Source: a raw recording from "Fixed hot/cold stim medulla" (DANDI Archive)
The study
The authors image live larval zebrafish while the water flowing past them is warmed and cooled, to ask how medulla neurons represent hot and cold. Optical planes were recorded one after another, each during its own run of the same roughly 18 min temperature sequence.

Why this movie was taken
It is one plane (index 1) of many from fish 62, 5 days post fertilisation, nac -/-; Elavl3-H2B:GCaMP6s. It was not chosen for what it shows and may be uneventful. One grey panel: the indicator sits in neuronal nuclei, so each small spot is a nucleus that brightens when its neuron is active. Aimed at the medulla; neighbouring regions may be included. 171 frames, 0-1068 s, each a 6.3 s average (15 raw frames), so faster events are blurred. Pixels 0.893 µm; 0.8 px smoothing; fixed contrast, gamma 0.75; no motion or bleaching correction; focus can drift; speckle is photon noise; the view may be rotated or mirrored. Approximate temperatures: 24.5 °C to 48 s; 20.7 at 87 s; 23.9 by 146 s; 27.8 by 201 s; about 30.7 at 232-316 s; 20.4 at 430 s; 19.3 at 507 s; 25.2 at 635 s; about 30 at 673-767 s; 24.5 at 879 s; 19.3 at 976 s; 26.3 at 1034 s; 26.6 at 1068 s.

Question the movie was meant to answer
Does nuclear fluorescence in this plane change with water temperature, and if so where and when?

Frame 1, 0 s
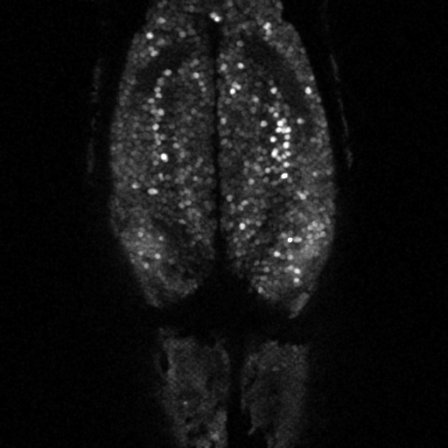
A live 5-day-old zebrafish larva is held near 24.5 °C, and its hindbrain neurons are showing their baseline before the first cooling. Two densely packed halves flank a dark midline, most likely the dorsal medulla. The nearly nucleus-free bands inside them are probably neuropil or fibre tracts. The medulla narrows away from the gap, toward the spinal cord, so the gap lies at its head end. The paired dim strips beyond the gap contain few clear neuronal nuclei; deeper planes of this fish show bands of nuclei there, so they are probably dorsal cerebellum or its covering rather than trunk.

In other larval zebrafish work, trigeminal sensory neurons report skin temperature to hindbrain circuits, where signals for heating, cooling and absolute temperature are reshaped and passed to swim control. When a neuron fires, calcium enters the cell and spreads to the nucleus, where H2B-tethered GCaMP6s brightens. This signal is slow, so it suits responses lasting seconds better than single spikes. The cooling and warming cycles will test whether neurons follow hot, cold or change itself, and whether they do so repeatably.

At rest, most nuclei are dim and a minority bright. The bright ones form lengthwise rows on both sides, more conspicuous on one. These rows may reflect columns of related hindbrain neurons. One frame cannot separate ongoing activity from high indicator expression, and a tilted plane could explain the asymmetry.

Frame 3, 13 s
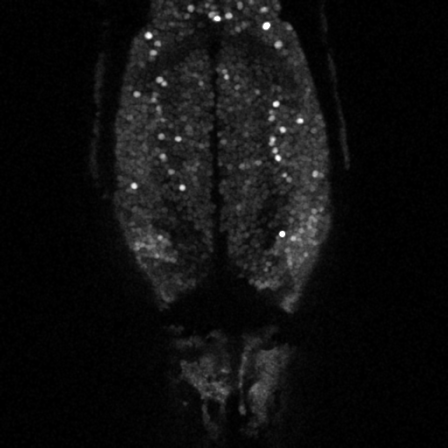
The water is still near 24.5 °C, so this fall in bright nuclei cannot be a response to cooling. Much of it probably comes from different neurons entering the optical plane. Between 0 and 6 s the brain outline narrows and the dim tissue beyond the gap changes shape, which calcium alone could not cause. The crowded bright row on one side thins to a sparser chain, many medial nuclei drop out, and several nuclei at the end opposite the gap brighten.

Some neurons may also have quieted after a burst at scan onset, since larvae can respond to the imaging laser. Nuclear GCaMP6s would take seconds to fade, but the shift in plane prevents a clear test.

From 6 to 13 s the anatomy is steadier and most bright nuclei persist, with a few changing in brightness. Sustained firing or high expression could explain those that persist. The later frames are therefore a better pre-cooling baseline than the first.

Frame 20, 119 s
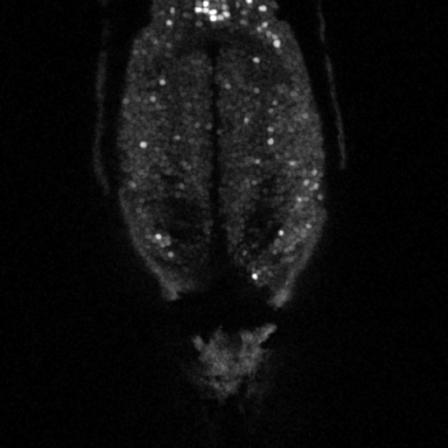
Neurons on both sides of the midline become active with the first cooling and fall quiet as it ends. On one side a compact cluster, set back from the gap, starts at 50 s, close to cooling onset; it strengthens at 57-63 s, is brightest at 75-94 s around the coldest point, falls by about half at 101 s and is faint by 113 s. The same nuclei hold their relative positions and the tissue beyond the gap looks alike from 44 to 101 s, so calcium activity explains this better than focus. The water is still only about 22 °C at 101 s but has been warming since 87 s, so these cells may respond to falling temperature, or need cool water that is not warming. One cooling cannot exclude swim-related or spontaneous firing, especially as one nearby neuron flares at 50 s, dims at 63 s and flares again.

The chain across the midline flares at 31-38 s before any cooling and subsides at 44 s, so it can fire without it; it then climbs again with the cluster and fades with it by 113 s. The midline group opposite the gap intensifies and stays bright during early rewarming, suggesting longer-lasting activity.

Between 101 and 119 s the outline and tissue beyond the gap change again, so the last part of the widespread loss probably includes a plane shift.

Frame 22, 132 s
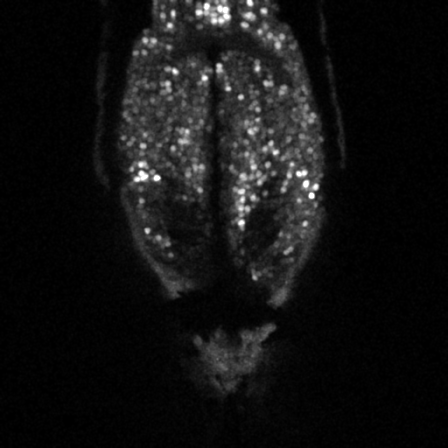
Neurons on both sides of the medulla become active together once rewarming has ended and the water is holding near 23.7 °C. At 119 s the tissue is mostly quiet; by 126 s many scattered nuclei have brightened, and by 132 s more have joined. The densest response is a lengthwise row beside the midline on one side. Across the midline, a compact lateral cluster recruits slightly later, from essentially one bright nucleus at 126 s to several at 132 s. Landmark nuclei keep their relative places and the outline barely changes, so calcium entry, not refocusing, explains most of this. The sparse view at 119 s therefore probably reflected genuine quiet as well as the earlier plane shift.

Temperature rose only until about 113 s, whereas this recruitment starts some 10 s later and takes seconds. A delayed response to warming or to its end is possible, but a swim or arousal event engaging many hindbrain circuits fits at least as well; only repetition at later warmings could separate them. The midline group opposite the gap stays bright, while the bright nucleus nearest the gap fades, so activation is selective.

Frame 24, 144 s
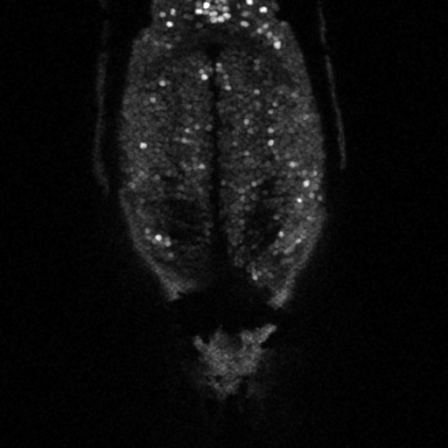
The shared burst is now subsiding: neurons on both sides of the medulla that brightened together by 132 s are dimmer at 138 s, and most are near their resting level by 144 s. The row beside the midline and the compact lateral cluster across from it both fade in steps, while the outline and landmark nuclei hold still. This fits calcium being cleared from the nuclei after firing has dropped, more than a change of focus.

The water has not turned cool again, so most of these neurons are not tracking warmth itself. A transient response to warming that adapts, or to its slowing, remains possible, but a brief swim or arousal event probably fits better.

The decline is selective. The midline group opposite the gap stays bright, one lateral nucleus peaks later, at 138 s, and another nearer the gap brightens at 144 s as its neighbours stay dim, suggesting separately timed activity.

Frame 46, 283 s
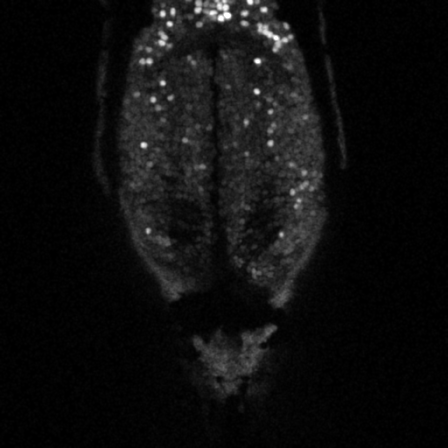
Small groups of neurons on both sides become active as the water warms and stay active while it is held near 30.7 °C. Beside the dark arc opposite the gap, lateral clusters strengthen on both sides and are bright from 239 to 283 s. A lateral pair, inconspicuous earlier, joins them. Across the midline, one neuron is already brightening at 170 s and strengthens further by 239 s, while its neighbour becomes strongly bright only by 239 s. Landmark nuclei line up with those seen at 144 s, so calcium entry is likelier than refocusing, although slight blurring at 214 s obscures the exact onset.

Persistence on the hot plateau suggests firing that follows warmth rather than its rate of rise, with individual thresholds probably differing. Slow calcium clearance or an aroused state could also contribute; the coming cooling will test this.

Most medial neurons and the lateral cluster from the earlier burst remain largely dim, weakening the idea that warmth alone drove that burst. Brief events between the sampled times could be missed.

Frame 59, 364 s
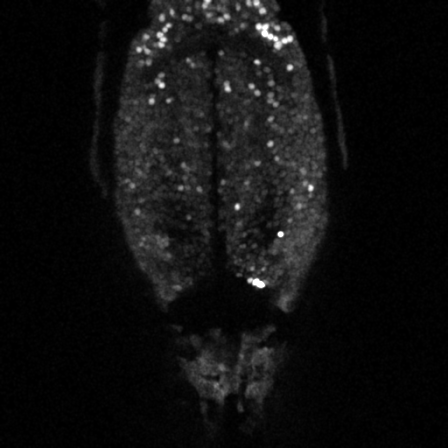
As the water begins to cool, hindbrain activity changes slowly, with one strong new group at the gap edge. The lateral neuron bright through the plateau weakens by 339 s, although the outline holds still; it was equally bright at 144 s in 24 °C water, so it does not simply need heat. Meanwhile a lateral neuron toward the gap on the other side strengthens from 339 s, as do a neuron beside the midline and one near the dark arc. That lateral neuron was already bright before the first cooling, whenever the tissue had its present look, so plane shift may explain much of its gain. A compact group at the gap edge rises at 352 s and is intensely bright by 358-364 s.

Interpolation puts the water at 28-26 °C, well above the starting temperature, so falling temperature is a likelier drive than cold itself. The gap-edge group is not the set active in the first cooling, which lay about 70 µm farther back and is still silent; the gap edge itself stayed dim then. Its brief flicker at 308 s, before cooling, leaves spontaneous firing possible.

The clusters beside the dark arc stay bright and even strengthen, weakening my suggestion that they follow warmth. Tissue shape changes between 352 and 364 s, as the gap-edge group appears, so some gains and losses are probably plane shift.

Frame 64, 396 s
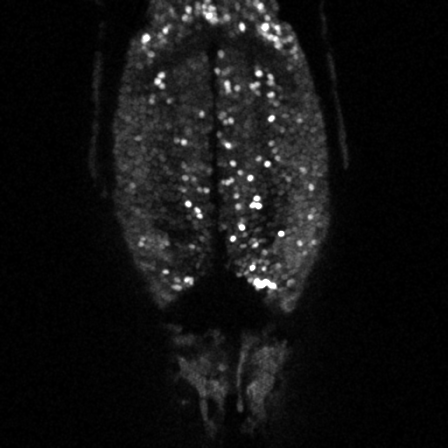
The neurons that fired in the first cooling are now firing again as the water falls through roughly 25 to 23.5 °C, on both sides of the medulla. The compact cluster, now clearest as a trio, is silent at 371 s, emerges at 377 s, becomes intense by 383 s and stays bright; two neurons between it and the gap follow by 390 s. They sit in the same places as at 57-94 s, so this is probably a repeatable response in the same cells. Onset near 25 °C resembles the first time, when they started at about 24 °C, whereas the fall from 30 to 26 °C left them silent. They therefore seem to need water near or below about 25 °C as well as cooling. The gap-edge group widens, and counterparts across the midline brighten by 390 s; neither showed comparable activity in the first cooling.

The medial chain across from the trio flares at 377 s, fades, then flares again at 396 s. Such pulses during steady cooling probably reflect swim bouts or arousal added to the thermal drive. One medial neuron dims as its neighbours rise, arguing against a general brightness change.

The plane still drifts slowly, and nuclei near the dark arc rearrange between 390 and 396 s, so their losses there are probably plane shift.

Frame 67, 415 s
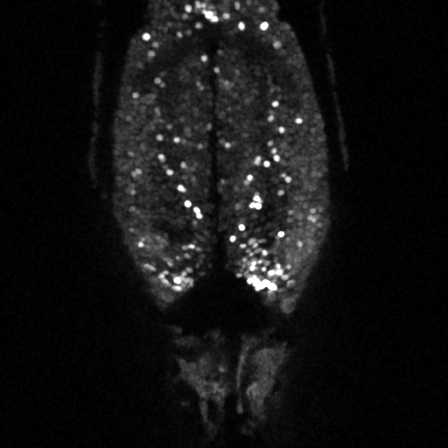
Cooling is now recruiting whole sets of neurons on both sides. Interpolation takes the water from about 23.5 to 22 °C, below the starting temperature. Both gap-edge groups fill in with newly bright nuclei, the denser side from 402 s and its partner mainly by 408-415 s. Across from the trio, an oblique chain lengthens away from the gap: its members nearest the gap were already bright, and those farther out strengthen from 402 to 415 s. Neurons also brighten laterally on the trio's side. Landmark nuclei hold still, so calcium entry fits best, and the staggering suggests differing thresholds or spreading network drive.

Meanwhile, neurons beside the midline and several near the dark arc dim in steps, probably after a brief burst around 396 s, although residual plane shift may contribute near the arc. The chain I called pulsing has stayed bright since 396 s, so swim bouts now look less likely to explain it.

Falling temperature and cold now coincide; the coming cold period should help separate them.

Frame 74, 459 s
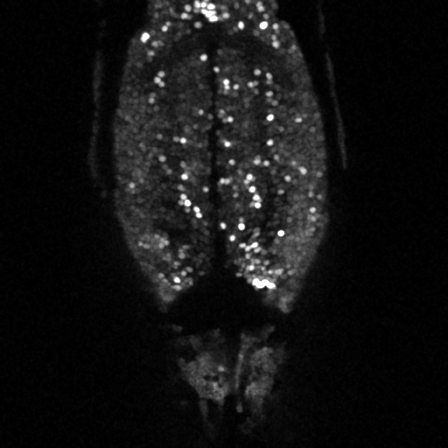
Gap-edge neurons recruited by the cooling ramp begin to decline although the water stays cold, but much of the final drop is probably a change of plane. Interpolation puts the water near 20 °C at 459 s, with cooling much slower after 430 s. The denser gap-edge group peaks at 440-446 s, loses about a third of its bright extent by 452 s while the tissue still looks steady, then shrinks to a core by 459 s as the tissue beyond the gap starts to change. Its weaker partner across the midline holds until 452 s and drops only at that same step. A response mainly to falling temperature could explain the first part; the core could still encode cold.

The trio and the oblique chain remain bright at 459 s, so these cells do keep firing in cold water that is barely cooling. Other neurons start later: one beside the trio strengthens from 440 s, new neurons join the chain, and one near the midline rises from 452 to 459 s. These could favour sustained cold, or reflect spontaneous activity.

Near the dark arc, the same sets of nuclei vanish and return together, so the plane is probably switching between two depths. The dimming there by 415 s was therefore probably more plane shift than the end of a burst.

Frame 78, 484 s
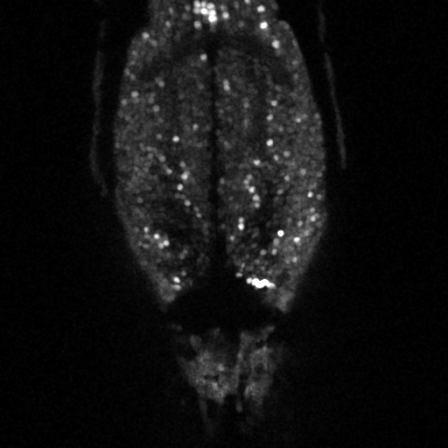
With the water held near 20 °C and cooling only slowly, some neurons recruited by the ramp weaken while others stay active. The denser gap-edge group loses its surrounding nuclei mainly between 459 and 465 s, just as the tissue beyond the gap changes, then keeps nearly the same extent through 477 s; this loss is therefore better explained by a shift of plane than by adaptation. From 465 to 477 s the tissue is steady, and the oblique chain across the midline declines gradually, especially its members nearest the gap, while the leading cell of the trio stays bright. That decline is probably real and fits partial adaptation in some cells. The trio and chain then dim together at 484 s, when neighbouring nuclei also change, so that step may be a brief movement.

The gap-edge core stays intensely bright and even gains a neighbour by 465 s. Slow calcium clearance cannot hold it so long, because the burst at 132 s was cleared within about 20 s, so continued firing is likelier, though saturated display could hide a decline.

Meanwhile lateral neurons toward the gap brighten on both sides from 465 s, possibly a later cold response or spontaneous activity; rewarming will test this.

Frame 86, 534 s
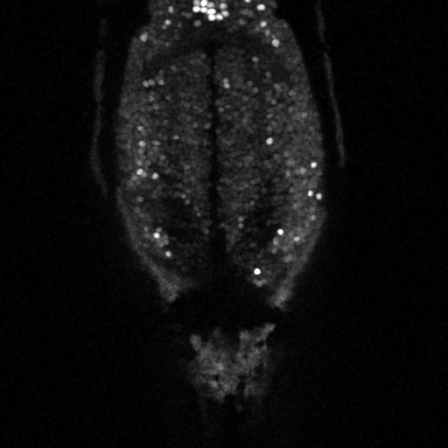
Neurons that kept firing through the cold now fall quiet around the start of rewarming, but a brief, shared burst comes first. At 490 s many lateral neurons on both sides and near the dark arc brighten together, and most have dimmed by 503 s. A swim or arousal event probably fits this better than a temperature response, since the water was barely changing.

The trio and the oblique chain recover from 490 s and are bright at 496-509 s, near the coldest point, so their 484 s dimming was not lasting adaptation: they can keep firing in steady cold. They dim at 515 s, lose about half their brightness by 521 s and are faint by 528 s, while the tissue beyond the gap still looks the same, so this is a real shut-off as warming starts. It repeats what they did after the first cooling, from 94 to 107 s. The gap-edge core has been shrinking since about 490 s, before any warming, which weakens sustained cold as its sole drive. A neighbouring neuron emerges at 515 s and stays bright through 534 s.

Lateral neurons brightening on both sides at 528 s do so in a steady plane, so this is another brief burst or an early warming response. The tissue changes only by 534 s, when plane shift can add to the losses.

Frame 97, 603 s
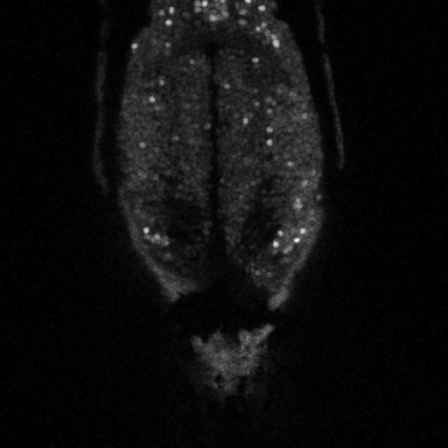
Most hindbrain neurons stay quiet as the water rewarms and then creeps upward, but small lateral groups near the gap become active at about 24-24.6 °C. On one side a single neuron, dim at 565 s, is bright at 578-591 s, and two neighbours strengthen by 603 s as it weakens. Across the midline a small group brightens only at 603 s. The tissue holds still after 547 s, so calcium entry fits better than refocusing. The staggering could reflect differing warming thresholds or spontaneous firing.

A brief flare at 584 s lights a lateral row on each side and is mostly gone by 591 s, too short to follow the slowly changing water; it probably reflects a swim or arousal event.

The neuron that came on around rewarming onset is still bright at 547 s, much dimmer by 559 s and faint afterwards, so it does not track warmth; a transient onset response is possible. The midline group opposite the gap weakens unevenly.

No broad medial burst like that at 132 s appears through 603 s, although the water has passed the same temperature, so a fixed warming threshold does not explain that burst. Many lateral neurons bright at 534 s vanish by 547 s as the plane shifts, so they cannot be called warming responses.

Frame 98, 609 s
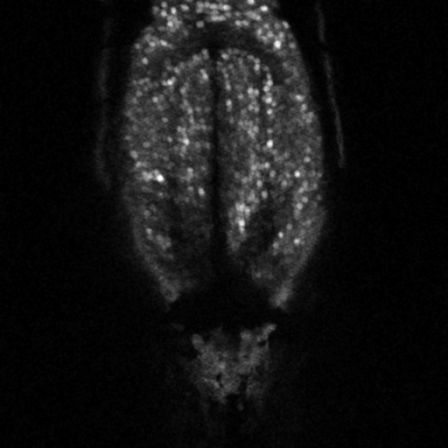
Many more neurons appear bright throughout the medulla and across the dark arc as the water drifts slowly up through roughly 25 °C, probably reflecting both a shared burst and a movement of the tissue. The side of the brain opposite the denser row draws inward, nuclei smear lengthwise and the tissue beyond the gap changes shape, so some nuclei are newly in view. The lateral groups near the gap dim at the same step, so their loss cannot be read as falling silent.

The layout recalls the 132 s burst, with a dense lengthwise row on one side of the midline and a compact lateral cluster across from it, though I cannot confirm the same cells. A shared response may therefore also follow this rewarming, but some 50 s after the fast part of it ended. The temperature is barely changing, whereas the onset takes no more than about 6 s and comes with tissue movement, so a swim or struggle fits better than a warming threshold. Stepwise fading in a stable plane would favour real firing.

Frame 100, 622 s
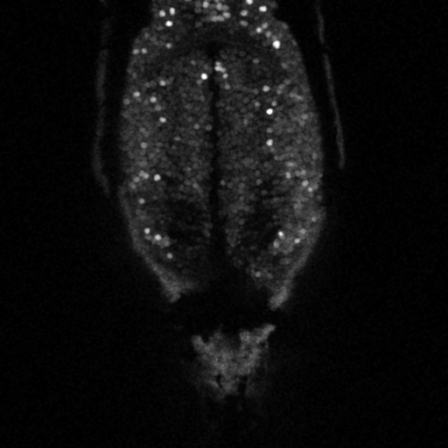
The shared burst is dying away while the water stays warm, near 25 °C and still creeping upward, so most of these neurons are not signalling warmth itself. Much of the drop from 609 to 616 s cannot be read as silence, because the nuclei sharpen and the tissue edge eases back outward, as expected if the plane is returning after a movement. From 616 to 622 s the landmarks hold still, yet the remaining bright medial nuclei keep fading. The dense row beside the midline thins and is near background by 622 s, and the lateral cluster across from it also weakens. This second step fits calcium clearance after firing, repeating the decay after 132 s, so a swim or arousal burst is likely, with an adapting warming response still possible.

The lateral groups near the gap and the midline group near the dark arc are clear again by 616 s and persist, so their loss at 609 s was probably a plane shift. Two neurons in a lateral row also stay bright, suggesting sustained, separate activity.

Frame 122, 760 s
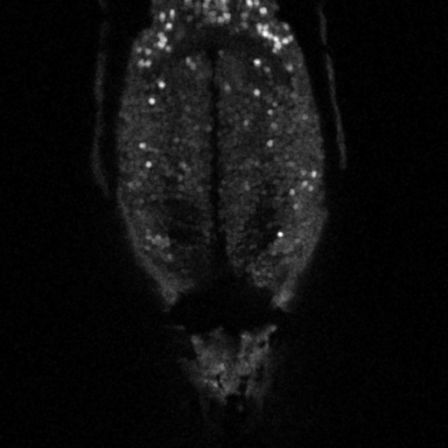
The same kind of warm-sustained firing seen on the first plateau returns as the water reaches and holds near 30 °C. Neurons in the lateral clusters beside the dark arc strengthen on both sides from 666 to 691 s and remain bright through 760 s. A lateral pair on one side stays active too, and across the midline one neuron is bright by 647 s while its neighbour becomes strong only by 691 s. This matches the order and layout of the first plateau. The tissue beyond the gap keeps much the same shape here as at 550-600 s, when these arc neurons were dim in 24 °C water, so warmth rather than focus explains them best, and thresholds probably differ between about 26 and 30 °C. Their lingering at 364 s outlasted the roughly 20 s in which calcium clears after a burst, so some firing must outlast the heat.

The midline group by the arc is lost by 647 s and most of the gap-side lateral groups by 666 s, so these may prefer cooler water or active warming. Tissue texture softens briefly over the same interval, however, and could contribute. One lateral-row neuron flares again at 735 s and fades by 760 s, suggesting separate, brief activity.

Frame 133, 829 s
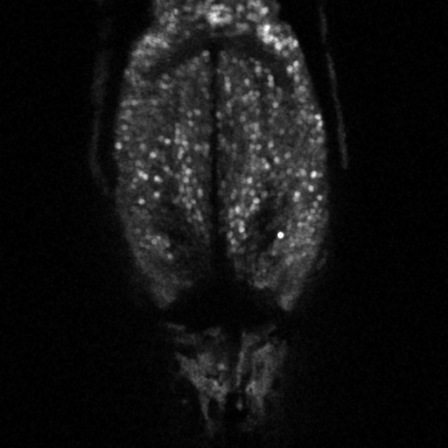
Activity changes around the start of cooling, but here the plane moves at the same time. Two lateral neurons that were bright in the warmth fade from 773 s and are faint by 792 s; the tissue beyond the gap also changes over 760-785 s, so this fading alone does not prove that they need heat. Meanwhile a pair beside the midline, across from them, emerges at 773 s and is bright by 792 s, and neurons on both sides join in steps through 817 s, after the tissue has settled. By interpolation the water falls from about 28 to 26 °C over those later steps, so falling temperature is a likelier drive than cold. A neuron toward the gap, already bright at 760 s, intensifies by 773 s and stays so, but it was equally bright in 24.5 °C water before the first cooling, and it brightens each time the tissue takes on this look. The trio and the gap-edge group stay dim. The arc clusters linger for tens of seconds into the cooling, longer than calcium clearance, so a cue other than warmth remains possible.

At 829 s dense lengthwise rows appear on both sides, but arc nuclei blur and the outline shifts. The plane has probably moved, perhaps with a swim, so this cannot yet be called mass recruitment by cooling.

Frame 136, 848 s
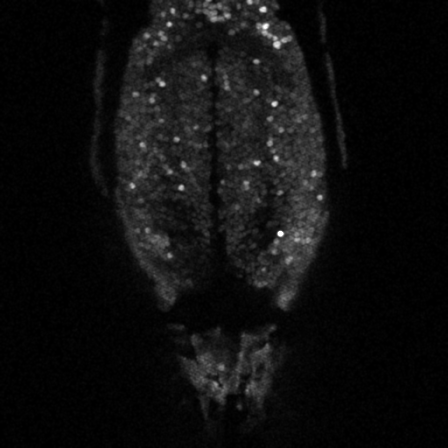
The widespread burst near 829 s is dying away while the water, no longer cooling fast, drifts slowly through about 25.5 °C, leaving a sparse set of active neurons. Nuclei sharpen by 836 s as the plane resettles, yet many neurons on both sides are still bright, so the dense rows were probably real firing as well as movement. The medial rows then dim strongly by 842 s and are near background by 848 s, and the lateral cluster across from the denser row fades with them. This fits nuclear calcium clearing after a brief swim or arousal event. A similar burst after cooling weakens a warming threshold as the general explanation.

The neuron toward the gap and a lateral chain on its side outlast the burst, suggesting separate, sustained firing; the gap-side neuron was just as bright in 24.5 °C water before any cooling, so cooling need not drive it. One medial neuron between that chain and the midline brightens at 842-848 s as its neighbours stay dim. Tissue beyond the gap changes slightly again at 848 s, so some final gains and losses may be plane shift.

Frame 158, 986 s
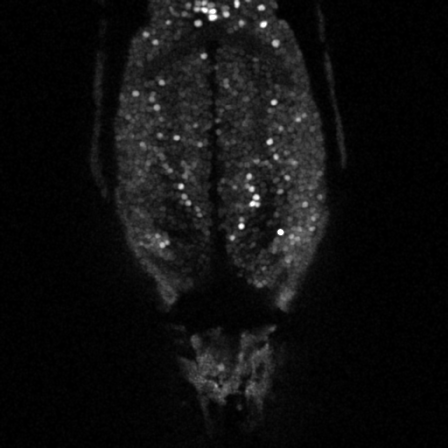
The cooling-responsive circuit comes on again, on both sides of the medulla, as the water falls from about 25 °C to its 19.3 °C minimum. The oblique chain flares near 854-860 s, and chain, trio and the two neurons nearer the gap flare together at 879-885 s, near 24.5 °C, just as slow drift gives way to faster cooling. All drop back by 892-898 s, then come on strongly from 905 s, near 22.5 °C, and stay bright through 980 s. The plane is steady across this second onset. These positions match both earlier coolings, so this is a repeatable response in the same cells.

Their silence while the water fell from 30 to 26 °C shows that falling temperature alone is not enough; in all three coolings they start only at about 25 °C or below. They also stay bright while the cold water barely changes, so cool water that is not warming describes their drive better than cooling rate. The early flare and gap could be added swim-related drive.

The gap-edge groups, by contrast, stay dim this time, although the tissue has the same look as when they were bright at 465-509 s. Their activity in the second cooling was therefore not a simple response to cold. Midline rows flare at 873 and 961 s, but arc nuclei change with them, so plane shift probably contributes. By 986 s, just after rewarming begins, trio and chain have started to dim, while one gap-side neuron stays bright throughout.

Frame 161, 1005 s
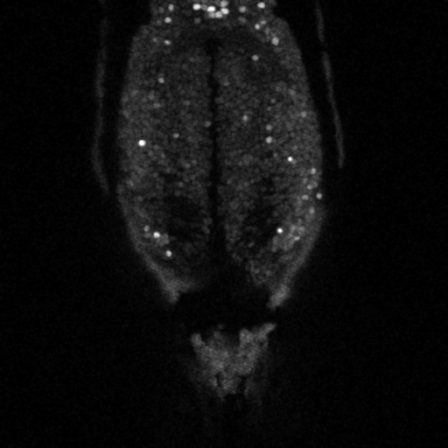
The cooling-responsive neurons shut off as rewarming gets under way, on both sides of the medulla. The trio and its neighbours toward the gap are still bright at 986 s, collapse by 993 s and are faint by 999 s, while the oblique chain across the midline fades with them. The tissue beyond the gap changes little through 993 s, when most of the fall has happened, so falling calcium explains this better than refocusing. It is the third such shut-off, after those at 94-107 s and 509-528 s.

By interpolation the water is only about 21-22 °C, colder than when these cells became intense on the way down. They therefore probably need cool water that is not warming; heating may inhibit them or withdraw their drive.

Meanwhile a lateral neuron on the chain's side brightens from 993 s, and another near the gap emerges at 999 s, candidate warming responses. The persistent gap-side neuron remains bright through 999 s, so it does not share the trio's shut-off. The plane is shifting by 999 s, so its dimming and the new lateral row at 1005 s may be partly refocusing.

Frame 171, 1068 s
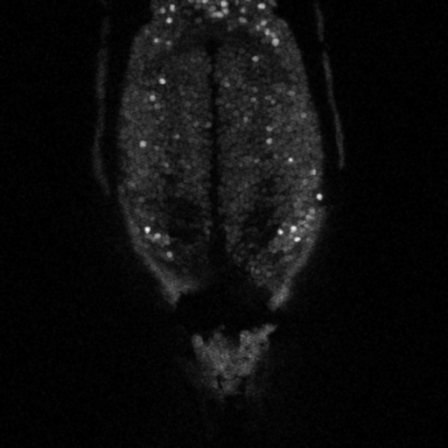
As the water rewarms, neurons across both sides of the medulla fire a brief shared burst, then leave small lateral groups active. Rows flanking the midline and lateral cells light up at 1011 s, are already fading at 1018 s and are mostly dim by 1024 s, while outline and landmarks barely change, so this is probably real firing rather than refocusing. By interpolation the water is about 24.6 °C at onset. All three rewarmings now carry a broad burst near 24-25 °C, so warming may promote it, perhaps by triggering a swim. But the first came on a plateau, the second during slow drift and this one in a fast ramp, and bursts at 490 and 829 s had no warming at all, so neither a rate nor a simple threshold fits, and chance swimming remains plausible.

Lateral neurons near the gap strengthen on both sides by 1049-1068 s, while the water stays near 25.5-26.5 °C, recalling the previous rewarming. The 1037 s gains may include some plane shift, but these persist afterwards. One lateral neuron, intense at 1005-1018 s, fades from 1024 s, as it also did after flaring near 540 s, suggesting a transient warming response. Most neurons beside the arc stay near rest, so the firing they showed at 30 °C probably needs more heat than this.

